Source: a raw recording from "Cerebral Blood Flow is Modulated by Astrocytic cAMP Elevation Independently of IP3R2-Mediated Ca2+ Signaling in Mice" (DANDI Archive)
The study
Astrocytes wrap the brain's blood vessels. The authors ask whether raising astrocyte cAMP changes vessel diameter, and whether that needs calcium release through IP3R2. They express bPAC, an enzyme that makes cAMP under blue light, in mouse cortical astrocytes by AAV.

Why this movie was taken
It is one of many vessel recordings comparing bPAC mice with controls and IP3R2 knockouts; it was not picked for its content and may be uneventful. Female, 12 weeks, ketamine-xylazine anaesthesia; somatosensory cortex from above, one-photon macroscope. The metadata list an Itpr2 (IP3R2) mutant strain, but the caption does not give the genotype. Albumin-mScarlet labels plasma, so vessels are bright; cAMP and calcium are not shown. Left: fluorescence. Right: smoothed change from the first 18 s, -5% (black) to +5% (white). Bright lines on both walls mean widening, dark lines narrowing, one of each movement. Blue light: 18.9-19.9 s; its leak can dim all vessels. The clip covers 0-119.2 s of a longer recording, four raw frames averaged per frame (0.8 s). Sideways shifts were corrected and broad brightness changes divided out. Scale not recorded.

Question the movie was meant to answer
Does the diameter of any surface vessel change after the blue-light pulse, and if so in which vessels, in which direction and when?

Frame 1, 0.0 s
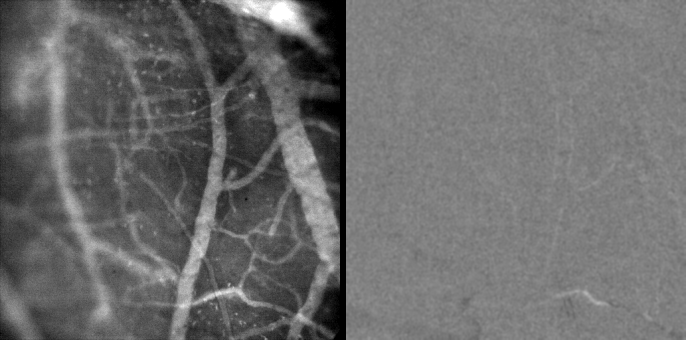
Pial vessels on the surface of somatosensory cortex carry blood here, their plasma filled with albumin-mScarlet. The broad right-hand trunk, mottled by streaming blood, is probably a vein. The smooth, sharply walled central trunk is probably a pial artery: its side branch meets the right-hand trunk but reappears on its far side, so it crosses that vessel rather than draining into it. The thin, bright vessel crossing the central trunk near the bottom of the field cannot be typed from shape. Arterial tone is set by smooth muscle, which contracts when its calcium rises and relaxes when cAMP or potassium channel activity increases. Astrocytes, unseen here, wrap vessels once they enter the cortex and can release signals that shift this tone. Blue light will make bPAC raise astrocyte cAMP; any diameter change would show whether that signal reaches the muscle, and IP3R2 knockouts test whether calcium release is needed. This animal's genotype is not given.

The pulse is still about 19 s away, so this is baseline, but the bed is not perfectly still. Faint bright lines follow the central trunk and its side branch, which are about 1-2% wider than their baseline averages, as spontaneous arterial vasomotion would produce. The thin crossing vessel is brighter than its own average as a single line through its core. Its width is not increased, so more plasma and fewer red cells in its lumen explain this better than dilation. Any later response must exceed these fluctuations.

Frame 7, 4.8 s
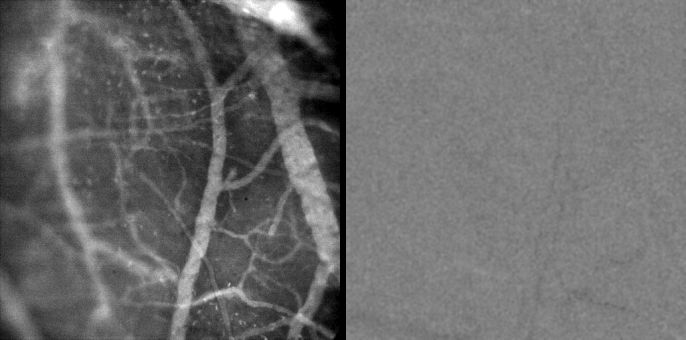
The central trunk, the probable artery, narrows slightly before any blue light arrives. It is within about 0.5% of its average diameter through 4.0 s, then 1.5% below it at 4.8 s, both walls edging inward as faint dark traces; its branches fall about 1% below average. Smooth muscle regaining tone across a connected arterial tree would do this. In awake mouse cortex, pial arterioles fluctuate spontaneously with a peak between 0.04 and 0.13 Hz while venules hardly change [PMC12096159], which supports the arterial label.

The thin crossing vessel loses its extra plasma signal independently. It stays bright through 3.2 s along the crossing stretch and is near average at 4.0-4.8 s, with a hint of dimming beyond its bend. Its width does not fall with its brightness, so a changing mix of plasma and red cells is more likely than constriction. Neither fluctuation can reflect bPAC activation by the pulse, and an arterial change of about 1.5% is now the baseline that a response must exceed.

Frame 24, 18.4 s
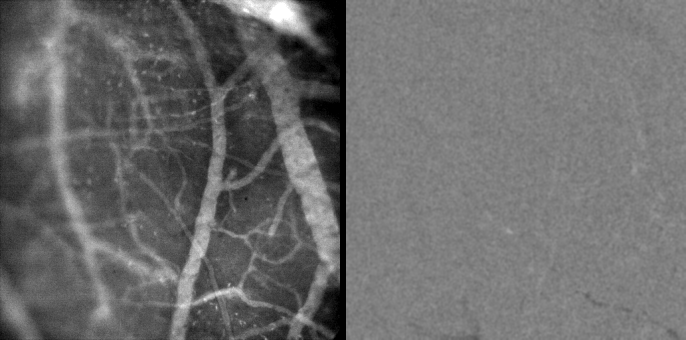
The arterial bed settles before stimulation. The central trunk recovers from its narrowing to about 1% above average at 8.0 s, then stays within roughly 0.6% of average to 18.4 s, with its branches drifting 1-2% low around 11-14 s. This completes one small, spontaneous cycle of smooth-muscle tone, not a regular rhythm.

The thin crossing vessel becomes richer in red cells or poorer in plasma instead. It is near average through 9.6 s, shows a hint of dimming at 11.2 s, then loses plasma signal along its crossing stretch and toward the lower right at 13.6 and 16.0 s. By 18.4 s the stretch over the trunk has mostly recovered, while the part beyond still looks dim. The loss is a single line through its core, and its width is about 1% greater rather than smaller, so spontaneous constriction is not supported. Uneven sharing of red cells at branch points makes their content vary in small cortical vessels [PMC6750893].

With the pulse about half a second away, that vessel is already recovering, so brightening soon afterwards would not by itself show an effect of astrocyte cAMP.

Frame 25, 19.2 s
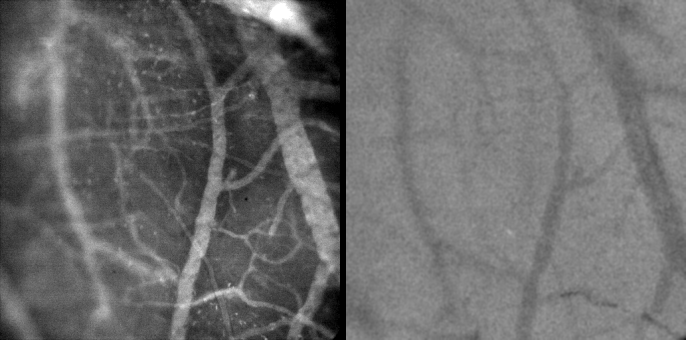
The blue light is now on, so bPAC in expressing astrocytes should be starting to turn ATP into cAMP, but no vessel response can yet be credited to it. Every large vessel loses plasma contrast within this one 0.8 s step, the probable artery as well as the probable veins. The loss fills each lumen rather than outlining its walls, and the central trunk's diameter stays within 0.1% of baseline, so nothing is narrowing: pulse light leaking into the camera adds background and lowers vessel contrast. Arteries and thin-walled veins would also not be expected to constrict together this fast.

The thin crossing vessel shows a darker, sharper line over and beyond the central trunk. Its far stretch was already dim before the pulse, so this probably combines its leftover plasma loss with the leak, which should affect a bright vessel most. Whatever outlasts the light will be the informative part, judged against the earlier fluctuations.

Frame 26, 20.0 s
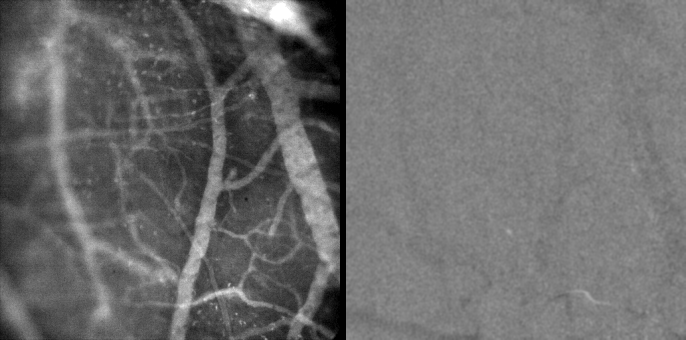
The large vessels regain their plasma signal as soon as the blue light ends, which supports reading their dimming as leaked light rather than constriction. The central trunk, the probable artery, is still within 0.2% of its baseline diameter. Only faint traces remain along the right-hand trunk, without paired wall lines, so no lasting diameter change is evident there.

The thin crossing vessel swings the other way around its bend, which is now slightly brighter than baseline, again as a single line. It was already recovering before the pulse, and its earlier brightness changes came without matching width changes, so its plasma content is probably rising again. Astrocyte cAMP is probably rising by now if bPAC is expressed, but a signal passing from astrocyte to muscle would usually need longer than about a second. A response should appear as paired wall changes in the artery that exceed its earlier fluctuation of about 1.5%.

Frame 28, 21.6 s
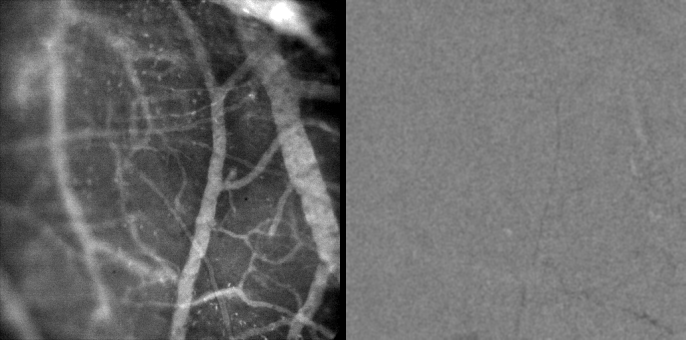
The central trunk, the probable artery, narrows slightly about 2 s after the light comes on. It is 0.9% below its baseline diameter at 20.8 s and 1.5% below at 21.6 s, and its branches are about 2% below. One dark wall line is clearer than the other, but both walls have moved slightly inward, so smooth muscle is tightening rather than the tissue simply shifting. The dip matches the unstimulated one near 5 s in size, so it can be vasomotion; an early constriction triggered by the light cannot be separated from that in one trial.

The thin crossing vessel does not hold its brightening. Plasma signal extends a little further along it at 20.8 s, then returns near baseline by 21.6 s while its continuation toward the lower right dims, as in its earlier, width-independent changes. The right-hand trunk shows faint bright patches rather than paired wall lines, probably shifting blood streams. Nothing yet shows dilation after the rise expected in astrocyte cAMP.

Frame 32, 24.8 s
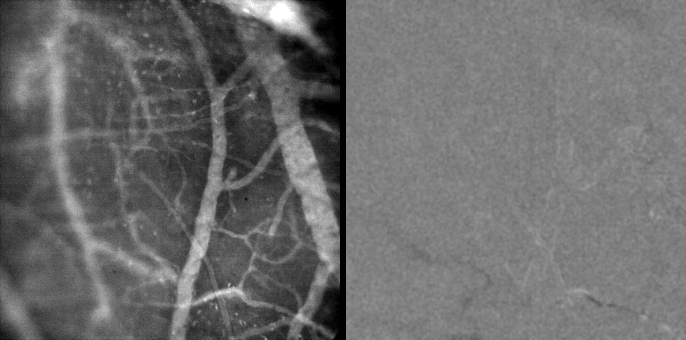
The probable artery turns from slight narrowing to the first sign of widening. The central trunk is still 1.5% below baseline diameter at 22.4 s and 1.0% below at 23.2 s, crosses baseline at 24.0 s and is 1.4% above it at 24.8 s, about 6 s after light onset; its branches are about 2% above. Faint bright lines on both trunk walls, a brighter edge on the side branch and a brighter thin oblique vessel crossing the trunk accompany this. Smooth muscle is probably relaxing through the tree, and the timing would allow an astrocyte signal, but this rise is still about as large as baseline vasomotion and must grow to count.

The thin crossing vessel loses plasma signal around its bend and beyond at 22.4-24.0 s, then turns bright at the bend while staying dark farther on. Such opposite segments, changing within 0.8 s, suit passing differences in red-cell content better than a wave of contraction. A dark trace also strengthens by 24.8 s across the left trunk's side branch, along a narrow vessel and without paired walls, so it may be a similar change in content.

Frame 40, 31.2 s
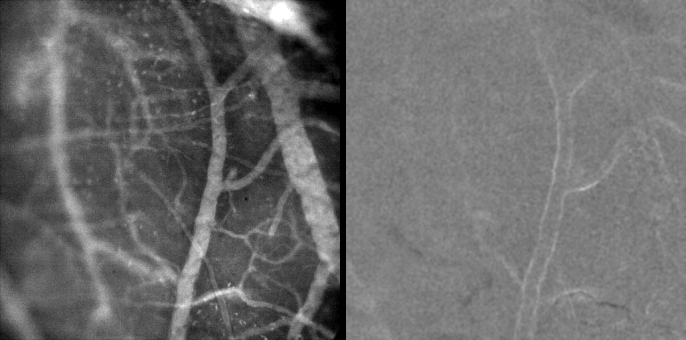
The central trunk is now widening, about 6-12 s after the blue light came on. Its diameter rises from 1.7% above baseline at 25.6 s to 4.5% at 31.2 s, about three times its largest earlier excursion, and paired bright lines run along most of both walls. The dilation belongs to a whole arterial tree: both upper fork limbs and the side branch widen, and that branch still shows widening where it reappears beyond the right-hand trunk. A shift would brighten one wall and darken the other, so smooth muscle must be relaxing. Relaxation may spread between muscle and endothelial cells through gap junctions. Astrocyte cAMP fits the timing, but one vessel bed cannot prove the cause.

The thin crossing vessel keeps changing its plasma content: its bend brightens at 25.6 and again at 30.4-31.2 s, with darkening beyond. To the left, the dark trace near the side branch of the left trunk hooks across it along a separate narrow vessel; it fades by 27.2 s and returns by 31.2 s, again without walls. The left trunk shows no clear widening.

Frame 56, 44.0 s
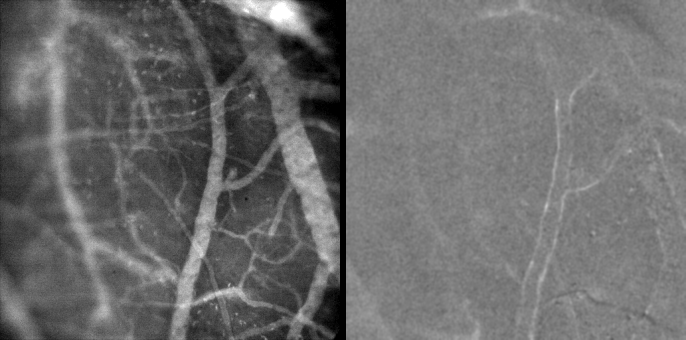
The pial artery forming the central trunk reaches its widest, then begins to ease. It is 5-6% above baseline diameter at 34-38 s, peaks near 6.6% at 40.0 s and is still 4.7% wider at 44.0 s, about 25 s after the pulse, with both walls moved outward. This exceeds every earlier fluctuation, so its smooth muscle stays relaxed. The side branch widens by about 8-9% near its origin and 6-7% where it emerges beyond the right-hand trunk. The upper left fork limb has fainter lines by 44.0 s but remains 3-4% wider. Some lines on the right-hand trunk are this arterial branch crossing it; the trunk itself gains only about 1%, as a vein passively receiving more blood might.

The thin crossing vessel brightens around its bend at 33.6-35.2 s, then darkens beyond it from 37.6 s, with its width unchanged or slightly greater, so its plasma content is changing rather than its muscle tone. It shows no sustained dilation, and nothing suggests it supplies the trunk. The left trunk's upper part stays constant.

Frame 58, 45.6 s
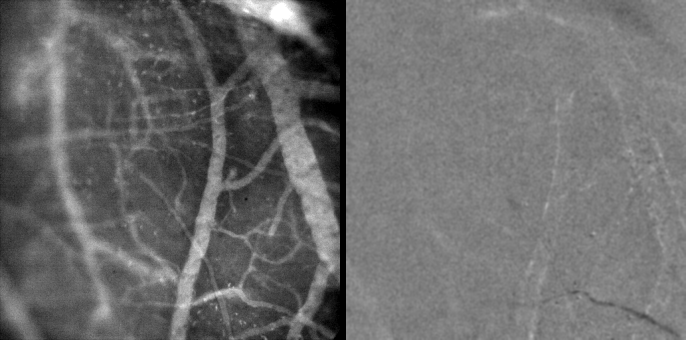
The central trunk abruptly loses half its dilation about 26 s after the pulse. It is 4.1% wider than baseline at 44.8 s but only 2.0% at 45.6 s, and the fork limbs and side branch fall with it, leaving fragments of their wall lines. Both trunk walls move inward while the trunk and neighbouring fine vessels keep their position and sharpness, so tilt or focus is unlikely. Smooth muscle has probably contracted briefly across the tree, as vasomotion riding on the dilation; the 1.5% fall between 4.0 and 4.8 s shows that this artery can change nearly as fast without stimulation. Falling cAMP would probably act more gradually.

The thin crossing vessel darkens sharply beyond its bend in the same period, losing about a fifth of its contrast while its apparent width grows about 5%. Constriction should not widen it, so more red cells in its core are likelier, perhaps as flow is redistributed. Faint traces persist along the right-hand trunk.

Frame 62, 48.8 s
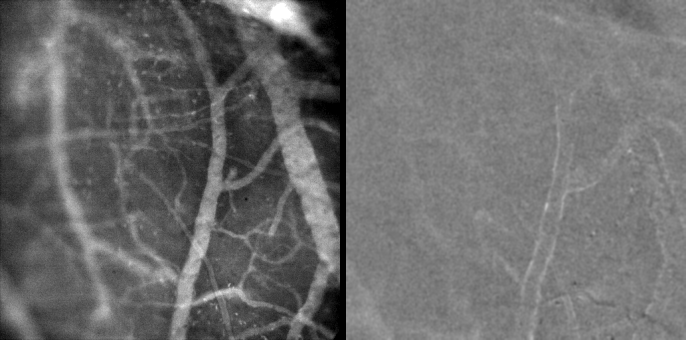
The pial artery dilates again within about 3 s. The central trunk goes from 2.0% above baseline diameter at 46.4 s to 2.6% at 47.2 s and 4.0% at 48.8 s, with both walls bright again along most of its length. The side branch toward the right-hand trunk and the small branch joining from the left return with it. One connected tree tightening and relaxing together, without sideways movement or loss of sharpness, fits vasomotion superimposed on a longer relaxation of smooth muscle. This peak is lower than the one at 40 s, so the underlying dilation is probably already declining.

The thin crossing vessel flips partly bright at 46.4 s, darkens again, then fades toward baseline by 48.8 s. Reversals this fast and patchy suit passing plasma and red-cell-rich stretches better than muscle contraction. Dilation persisting 30 s after the pulse remains compatible with astrocyte cAMP, but does not establish its cause.

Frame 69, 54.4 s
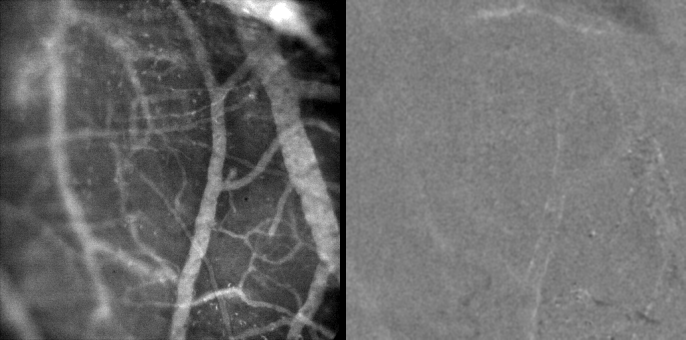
The pial artery tightens again, about 30-35 s after the pulse, but does not return to its resting diameter. The central trunk is 3.9% above baseline at 49.6 s, 3.4% at 50.4 s and 2.3% at 51.2 s, then holds near 1.8-2.0% through 54.4 s. Wall lines on the trunk and side branch fade accordingly, without turning dark. This is the second trough after the dilation peaked, so smooth muscle seems to be cycling while a smaller relaxation persists beneath. The residue is only slightly above the largest baseline fluctuation. Falling astrocyte cAMP could underlie the lower level, but it is unseen.

The thin crossing vessel darkens at 49.6-51.2 s, then fluctuates and is near baseline over the trunk by 54.4 s; its width does not shrink, so this remains a change in plasma content. An oblique thin vessel brightens only at 52.8 s, too briefly to count as dilation.

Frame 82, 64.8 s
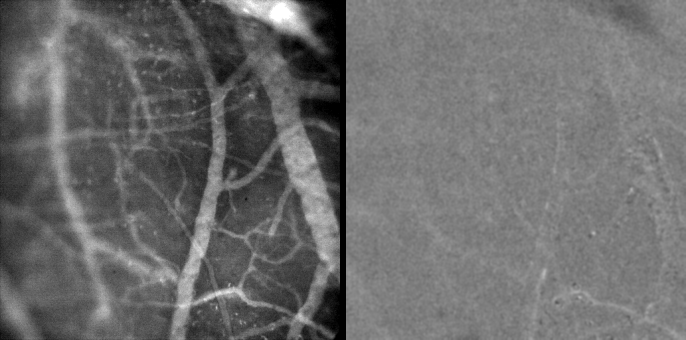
The pial artery dilates for a third time, then eases. The central trunk rises from 2.2% above baseline diameter at 55.2 s to 4.1% at 56.8 s, stays near 3.4% to 59.2 s and falls to 1.0% at 61.6 s; it regains 2.5% at 63.2 s and is back to 1.5% at 64.8 s, about 46 s after the pulse. Its fork limbs and side branch follow. Peaks near 40, 49 and 57 s, successively lower or level, make vasomotion on a declining dilation the likeliest reading: smooth muscle alternates tone while whatever relaxed it wears off. Smoothly falling astrocyte cAMP alone would not produce the reversals.

The thin crossing vessel goes from dark beyond its bend at 56.0 s to bright around it at 61.6 s, and along both stretches by 64.8 s. Its contrast rises about 6-13% while its width stays the same or slightly less, so more plasma in its lumen explains this better than relaxation.

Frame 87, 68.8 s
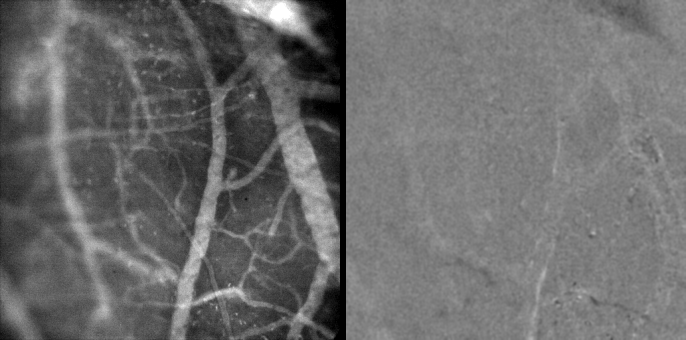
The pial artery keeps a small residual dilation about 50 s after the pulse. The central trunk rises from 1.6% above baseline diameter at 65.6 s to 2.1% at 68.8 s, with the branches near 3%. Bright lines run mainly along one wall at each level because the trunk has also shifted very slightly, but neither wall has moved inward, so its smooth muscle is still a little relaxed. This is about a third of the peak and only slightly above baseline vasomotion, so most of any response has worn off.

The thin crossing vessel quickly loses its extra plasma signal: it is near average at 65.6 s, and the stretch beyond the bend is dark from 66.4 s through 68.8 s. The narrow vessel hooking across the left trunk's side branch also darkens at 68.0-68.8 s, as it did near 31 s. Both changes are single lines without walls, so shifting red-cell content is likelier than repeated constriction. A faint line along one side of the left trunk is too weak to establish widening.

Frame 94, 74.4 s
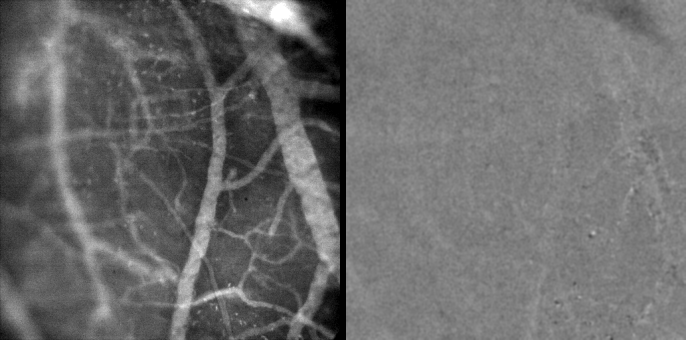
The pial artery reaches its resting diameter for the first time since the dilation began, about 55 s after the pulse. The central trunk widens briefly to 3.2% above baseline at 69.6 s, with the side branch toward the right-hand trunk, falls to 1.2% at 71.2 s, stays near 1-1.6% through 73.6 s and is within 0.1% of baseline at 74.4 s. The lines run mainly along opposite walls in the upper and lower trunk because it has shifted very slightly, but the total width still rises and falls in all its parts, as vasomotion would produce. No dark lines follow, so the trunk does not constrict clearly below baseline.

The thin oblique vessel crossing the trunk brightens at 69.6 s and again at 72.0-73.6 s, partly in step with it; shared pressure or inflow could fill both. The thin crossing vessel's dark stretch fades by 70.4 s, brightens at 72.0 s and is near average by 72.8-73.6 s; the narrow vessel near the left trunk has lost its darkening by 69.6 s. Both fit changing plasma content, with no sustained response.

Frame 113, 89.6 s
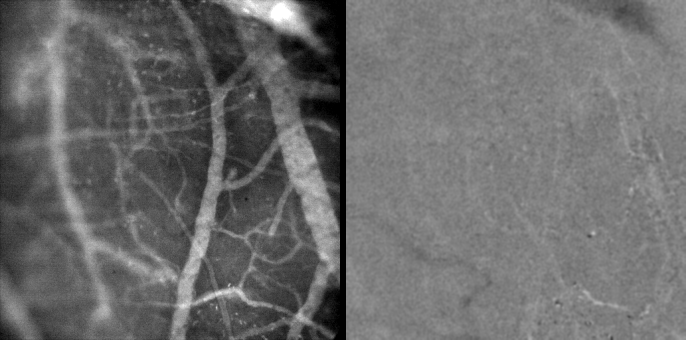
The pial artery dilates again about 60 s after the pulse. The central trunk climbs from 0.9% above baseline diameter at 75.2 s to 1.9% at 77.6 s and 3.0% at 80.0 s, with branches over 4% wider, then drops from 2.9% at 81.6 s to 0.1% at 84.8 s. Bright lines run mostly along opposite walls above and below, because the trunk has shifted very slightly, but its width increases at every level and the side branch and upper fork limb widen too. A late rise and fall of about 8 s fits vasomotion in the smooth muscle better than a smooth decay of astrocyte cAMP, although tone may still be easier to relax than before.

The thin crossing vessel brightens beyond its bend at 81.6-84.8 s, is near average at 87.2 s and is brighter by 89.6 s, as is the thin oblique vessel. The narrow vessel crossing the left trunk's side branch instead darkens abruptly at 89.6 s, as near 31 and 68 s. It does so along its length at once and without walls, so altered red-cell content is the likelier cause. Neither vessel shows a sustained response.

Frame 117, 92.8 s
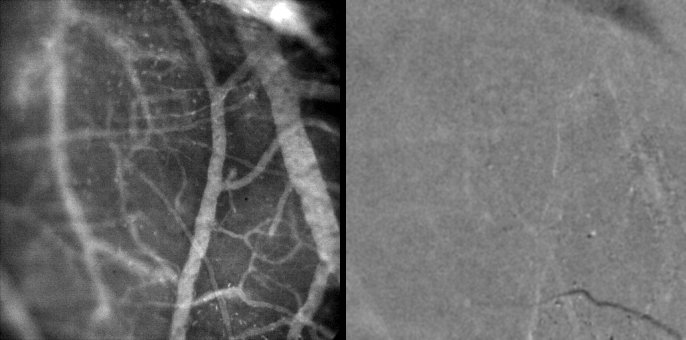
Blood in the thin crossing vessel probably becomes richer in red cells, about 73 s after the pulse, as its plasma signal swings from bright to strongly dark within about 2.4 s. It is brighter than baseline beyond its bend through 90.4 s and near average at 91.2 s. Its far stretch darkens at 92.0 s, and by 92.8 s one continuous dark line runs over the bend and onward. The loss lies in the core while the vessel's apparent width does not shrink, so smooth-muscle constriction is not supported; neighbouring fine vessels stay equally sharp, so focus is unlikely too. A change in which upstream branch feeds it could switch the mix of plasma and red cells this quickly.

The central trunk, the probable artery, goes from baseline diameter at 90.4 s to 1.2% above it at 92.8 s, within its baseline range of spontaneous vasomotion. The narrow vessel near the left trunk loses its darkening by 91.2 s.

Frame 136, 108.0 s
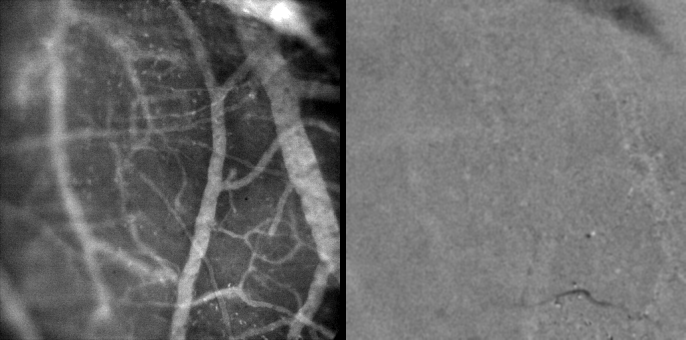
Blood in the thin crossing vessel keeps a low plasma signal for about 15 s, its longest clear dark phase, with partial easing. The dark line over the bend is strong to 97.6 s, weaker at 98.4-102.4 s and strong again at 104.0 and 107.2-108.0 s; the stretch beyond weakens by 100.8-103.2 s, darkens again at 105.6 s and fades by 108.0 s. Averaged over this phase, the far stretch loses about 18% of its contrast while its apparent width is about 5% greater. A contracting vessel should narrow, so more red cells and less plasma in its lumen are more likely. The cause of that lasting shift in content is not visible, and nothing links it to the pulse.

The pial artery forming the central trunk cycles around its resting diameter: 1.6% above baseline at 93.6 s, 1.0% below at 96.0 s, 1.9% above at 100.8 s and 0.3% below at 108.0 s. These swings are close to those before the light, so smooth-muscle vasomotion continues without a renewed sustained dilation. The right-hand trunk keeps patchy, uneven traces, without clear widening.

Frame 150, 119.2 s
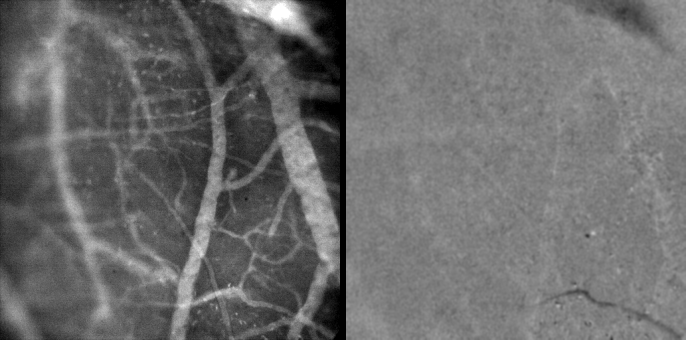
The pial artery remains near its resting diameter, about 90-100 s after the pulse. The central trunk varies between 0.8% below and 1.1% above baseline, its smooth muscle still showing small spontaneous changes. Faint one-sided lines at 115.2 and 119.2 s come with less than 1% widening and mostly reflect a very slight shift. Its dilation, clearest about 6-25 s after the pulse and declining through several cycles afterwards, therefore remains the best candidate response. Without matched controls or a known genotype, neither astrocyte cAMP nor IP3R2 can be identified as its cause.

The thin crossing vessel regains some plasma signal over the bend at 109.6-115.2 s, then loses it again; the stretch beyond is strongly dark by 117.6 s and one continuous dark line spans both at 119.2 s. Its width again does not shrink, so red-cell content probably varies rather than tone. A narrow hooked vessel near the left trunk's lower end brightens at 109.6 and again at 115.2 s, filling its lumen each time too briefly to count as dilation.

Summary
Pial arteries take their diameter from smooth-muscle tone; astrocytes touching vessels can release signals that alter it. The central trunk is probably a pial artery: its side branch crosses the right-hand trunk, probably a vein, and reappears beyond it, and the whole tree changes diameter together. Before the pulse it already fluctuated spontaneously by about 1.5%. During the blue light (19.2 s) large vessels dimmed across their lumens and recovered by 20.0 s, which is light leak, not constriction. The artery narrowed about 1.5% at 21.6-22.4 s, within baseline range, then widened from about 24 s: 4.5% by 31.2 s, peaking near 6.6% at 40.0 s. It fell to 2.0% at 45.6 s, then rose to about 4% near 49 and 57 s and 3% near 70 and 80 s, with troughs between, reaching baseline at 74.4 and 84.8 s. The thin crossing vessel changed brightness, not width in the matching direction, and was mostly dark from 92.8 s; its red-cell content probably varied. Astrocyte cAMP was never visible.

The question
Yes. The central trunk, both upper fork limbs and the side branch widened after the pulse, from about 24 s, most at 31-44 s, then declined through repeated partial dilations until about 84 s. Baseline at 18.4 s and return at 84.8 s frame this. The side branch widened most, about 8-10% near its origin. The right-hand trunk gained only about 1%, the left trunk's upper part nothing. The thin crossing vessel showed no sustained dilation, and no constriction is established. In one control recording, measured vessels averaged within 1% of baseline at 31-44 s; another recording from this mouse reached only about 1.6%. Micrometres are unknown. One pulse and an unknown genotype cannot show that cAMP caused the widening or whether IP3R2 mattered. Blue light itself is a concern: in awake mice it dilated arterioles in control animals too, and those authors cite positive responses to blue light under ketamine-xylazine [PMC10487464].

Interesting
First, one arterial tree dilated while the probable veins hardly changed. That selectivity points to relaxed smooth muscle rather than passive filling, and agrees with pial arterioles, not venules, showing vasomotion in awake mice [PMC12096159]. I am fairly sure of the artery; flow direction or a smooth-muscle label would settle it.

Second, the dilation waxed and waned together in trunk and branches, with peaks roughly 6-13 s apart, without matching shift or blur. Vasomotion on a slowly fading relaxation is likely, and gap junctions may have coordinated it. Breathing or blood pressure could contribute; simultaneous recordings of both would separate them.

Third, the thin crossing vessel lost about 18% of its contrast beyond its bend at 92.8-108.0 s while its apparent width rose about 5%. More red cells in its core are likelier than constriction, because constriction should not broaden it. I am moderately sure; labelled red cells and two-photon diameter would test it, and I have no evidence for a link to the pulse.

